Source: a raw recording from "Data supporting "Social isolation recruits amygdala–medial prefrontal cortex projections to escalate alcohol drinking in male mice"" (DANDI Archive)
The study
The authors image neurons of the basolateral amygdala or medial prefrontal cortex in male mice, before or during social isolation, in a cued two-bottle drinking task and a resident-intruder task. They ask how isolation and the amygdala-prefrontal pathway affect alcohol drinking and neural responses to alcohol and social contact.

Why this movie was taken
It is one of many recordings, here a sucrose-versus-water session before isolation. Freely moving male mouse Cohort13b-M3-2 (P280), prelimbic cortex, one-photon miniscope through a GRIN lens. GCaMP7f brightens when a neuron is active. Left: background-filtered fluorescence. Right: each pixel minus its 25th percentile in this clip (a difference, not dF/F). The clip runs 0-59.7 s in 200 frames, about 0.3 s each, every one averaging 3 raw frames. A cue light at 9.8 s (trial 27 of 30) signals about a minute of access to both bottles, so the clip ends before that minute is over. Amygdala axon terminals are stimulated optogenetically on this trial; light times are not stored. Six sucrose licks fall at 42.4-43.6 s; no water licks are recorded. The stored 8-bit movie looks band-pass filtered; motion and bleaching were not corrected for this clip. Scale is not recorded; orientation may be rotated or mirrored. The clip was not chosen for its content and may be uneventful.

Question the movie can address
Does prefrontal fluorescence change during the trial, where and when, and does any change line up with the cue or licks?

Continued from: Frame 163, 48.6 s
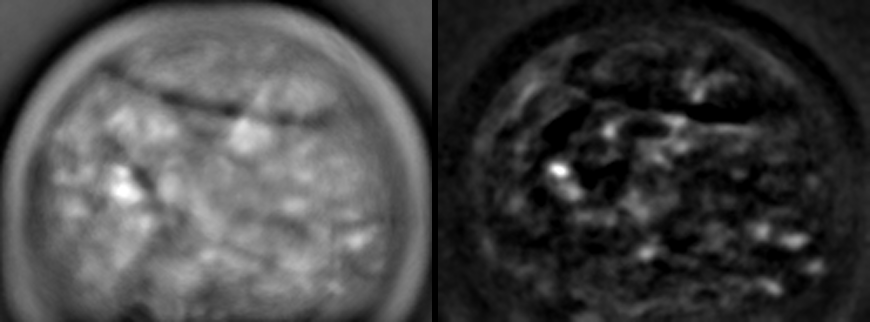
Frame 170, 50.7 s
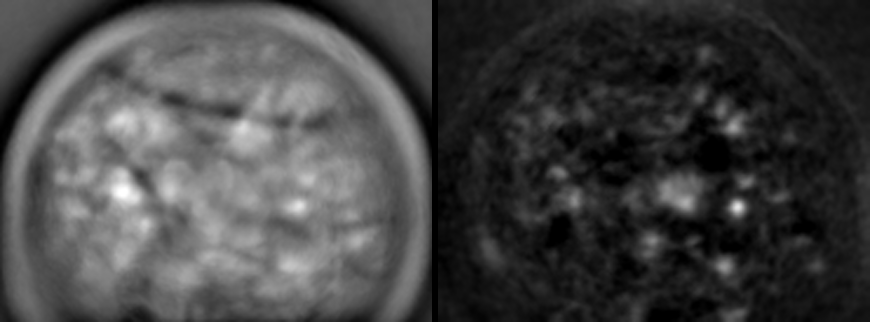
Prelimbic activity shifts from the left-side pair to a group near and right of centre 5-7 s after the last sucrose lick. A compact probable neuron right of centre is faint at 49.8 s, clear by 50.1 s and very bright at 50.4-50.7 s, also in the background-filtered view, suggesting a burst that loads calcium faster than it is cleared. It lies where the strong pre-cue neuron fired at 8.7-9.6 s, so the same cell is probably active again, now with neither cue nor lick close by. A broad central patch strengthens alongside it from 49.8 to 50.4 s, probably out-of-focus cells or neuropil, while a smaller source below them is already up by 49.2 s. All three persist as vessel banding returns at 50.1 s and vanishes by 50.7 s, so movement explains them poorly. Shared input could link them, but their lag behind licking gives no clear tie to sucrose.

The left-side pair and far-lower-right sources fade, consistent with slowed firing and calcium clearance. A round dark area beneath the vessel's right half, present by 50.4 s, covers the site of the rounded source active earlier and appears while the brain is nearly still, so a shift is unlikely. That source falling quiet, or filtering next to brighter neighbours, could produce it; it is not secure evidence of inhibition.

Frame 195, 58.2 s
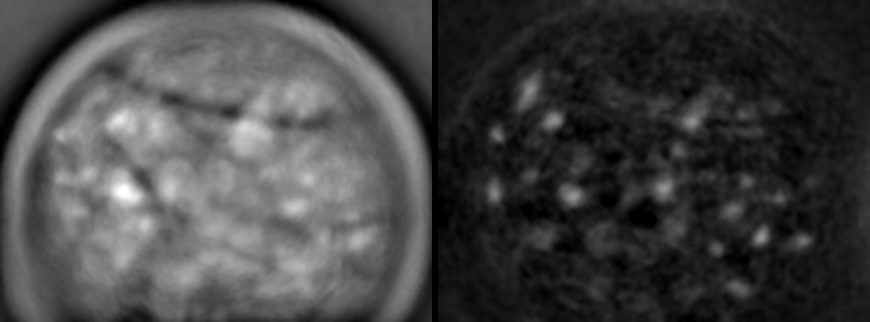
One right-of-centre prelimbic neuron dominates 7-10 s after the last sucrose lick, then activity spreads across a sparse, weaker set. That neuron, at the site of the strong pre-cue cell, intensifies from 50.7 s, is brightest at 51.9-53.1 s and has halved by 54.3 s, suggesting sustained or repeated spiking that then slows. Its smaller neighbour rises by 54.6 s and peaks at about 55.8 s as it dims; shared input or local connections could link them, but so could chance. The central patch also fades.

A compact upper-left neuron is bright by 54.6 s and persists after vessel banding disappears at 57.0 s, so movement alone explains it poorly. The compact neuron beneath the vessel's right half fires again at 56.4-56.7 s, then subsides. By 58.2 s, scattered sources at the left edge, centre and lower right have joined, probably as ongoing turnover. The round dark area beneath the vessel breaks up by 53.1 s and is gone by 57.0 s, so it was transient, but its cause stays unclear.

So far individual neurons change activity without a population-wide response to the cue or licks. A few cells do rise near each event, but about as many rise together at other times; one trial cannot exclude weak responses or amygdala influence.

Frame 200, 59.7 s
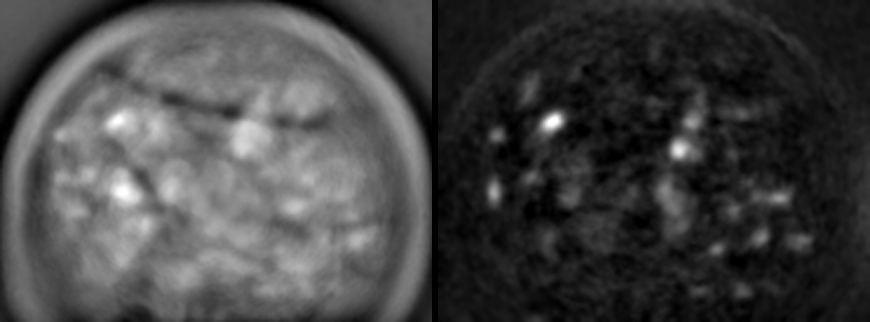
Two well-separated prelimbic neurons become strongly active within the same second, about 15 s after the last sucrose lick. The compact upper-left neuron, already raised, climbs from 58.8 s and stays very bright to 59.7 s, suggesting repeated spiking. The one beneath the vessel, active briefly at 56.7 s, is faint at 58.2 s, jumps at 59.1 s and begins to dim by 59.7 s, as expected after a brief second burst; a softer source at its right side may be a neighbouring cell or one of its processes. Both hold their positions with little vessel banding, so movement explains them poorly. Shared input could have driven both, but such coincidences also arise by chance.

A left-edge source also climbs to 58.8 s and stays up. The central source peaks near 58.8 s, then weakens and spreads downward, perhaps as an out-of-focus cell joins, while the left-side source beside the short vessel branch fades, consistent with slowed firing. The dark area beside the central source disappears by 59.1 s, so it is not evidence of lasting inhibition. The clip ends with the same sparse turnover seen before the cue.

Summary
Prelimbic neurons integrate amygdala and other inputs. When they spike, calcium enters and GCaMP7f brightens quickly. Strong signals here take about 2 s to halve, longer than the roughly 0.3 s reported for this sensor in fly visual neurons [PMC10060165], so firing probably tapers rather than stopping abruptly. Throughout this trial a small, changing minority of neurons was active. Before the cue, activity already passed from cell to cell, and a right-of-centre neuron fired strongly at 8.7-9.6 s. After the cue (9.8 s), at least five sources rose by 11.1 s; a left-of-centre one stayed bright from 10.8 to 13.8 s. Activity then moved to left-side cells (16-22 s), cells beneath the upper vessel (22-26 s) and the left-of-centre area again (28-36 s). A new set rose at 36-40 s, and part of it rose again around the licks (42.4-43.6 s). The left-side neurons followed (43.5-49 s), then the right-of-centre pre-cue neuron again (50-54 s), and two distant neurons together at 59.1 s. Brain shifts moved the dark, blood-filled vessel, producing bands and streaks that are not firing.

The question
Partly answered. Prefrontal fluorescence does change, in scattered, probably single neurons, before, during and after the task events, with no population-wide change at the cue or licks. After the cue, five sources rise within about 1.3 s, but several were already active at the same sites in the first 3 s, and as many sources rise together at other moments. Around licking, four sources active from about 39-40 s dip by 42.0 s and rise again at 42.0-43 s; some start just before the first lick, so sucrose contact alone cannot explain them. A left-side source begins to rise at 43.2-43.5 s, as licking ends. All of these matches could be chance on one trial. In other work amygdala stimulation activates some prelimbic units and suppresses others, only about a fifth of them in total [PMC9803354], so sparse mixed activity neither shows nor excludes its effect here, and light times are unknown.

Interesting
First, activity recurs in groups. Sources active at 0.6-2.7 s are active again at 11.1-13.8 s, and those of 38-40 s return around the licks; both similarities remain after brain position is regressed out and exceed that of time-shuffled traces. Shared input to loose ensembles could explain this. Confidence is moderate, because the periods were picked after viewing; demixed traces across all trials, with and without stimulation, would test it.

Second, two adjoining left-side neurons hand over activity in the same order at 18-21 s and 46-48 s, with peaks 2-3 s apart. Local connections or staggered shared input could produce this. Confidence is low to moderate, with only two repeats; more trials compared with shuffled data would test it.

Third, single sites fire in repeated bouts: the right-of-centre cell near 9, 20 and 52 s, and one beneath the vessel's right half near 18.6, 22.5, 38, 56.7 and 59 s. Neither follows the cue or licks consistently, which suggests coding of something unrecorded, such as posture, location or movement. Confidence in the recurrence is good and in its meaning low; aligning the activity to behaviour video would test it.

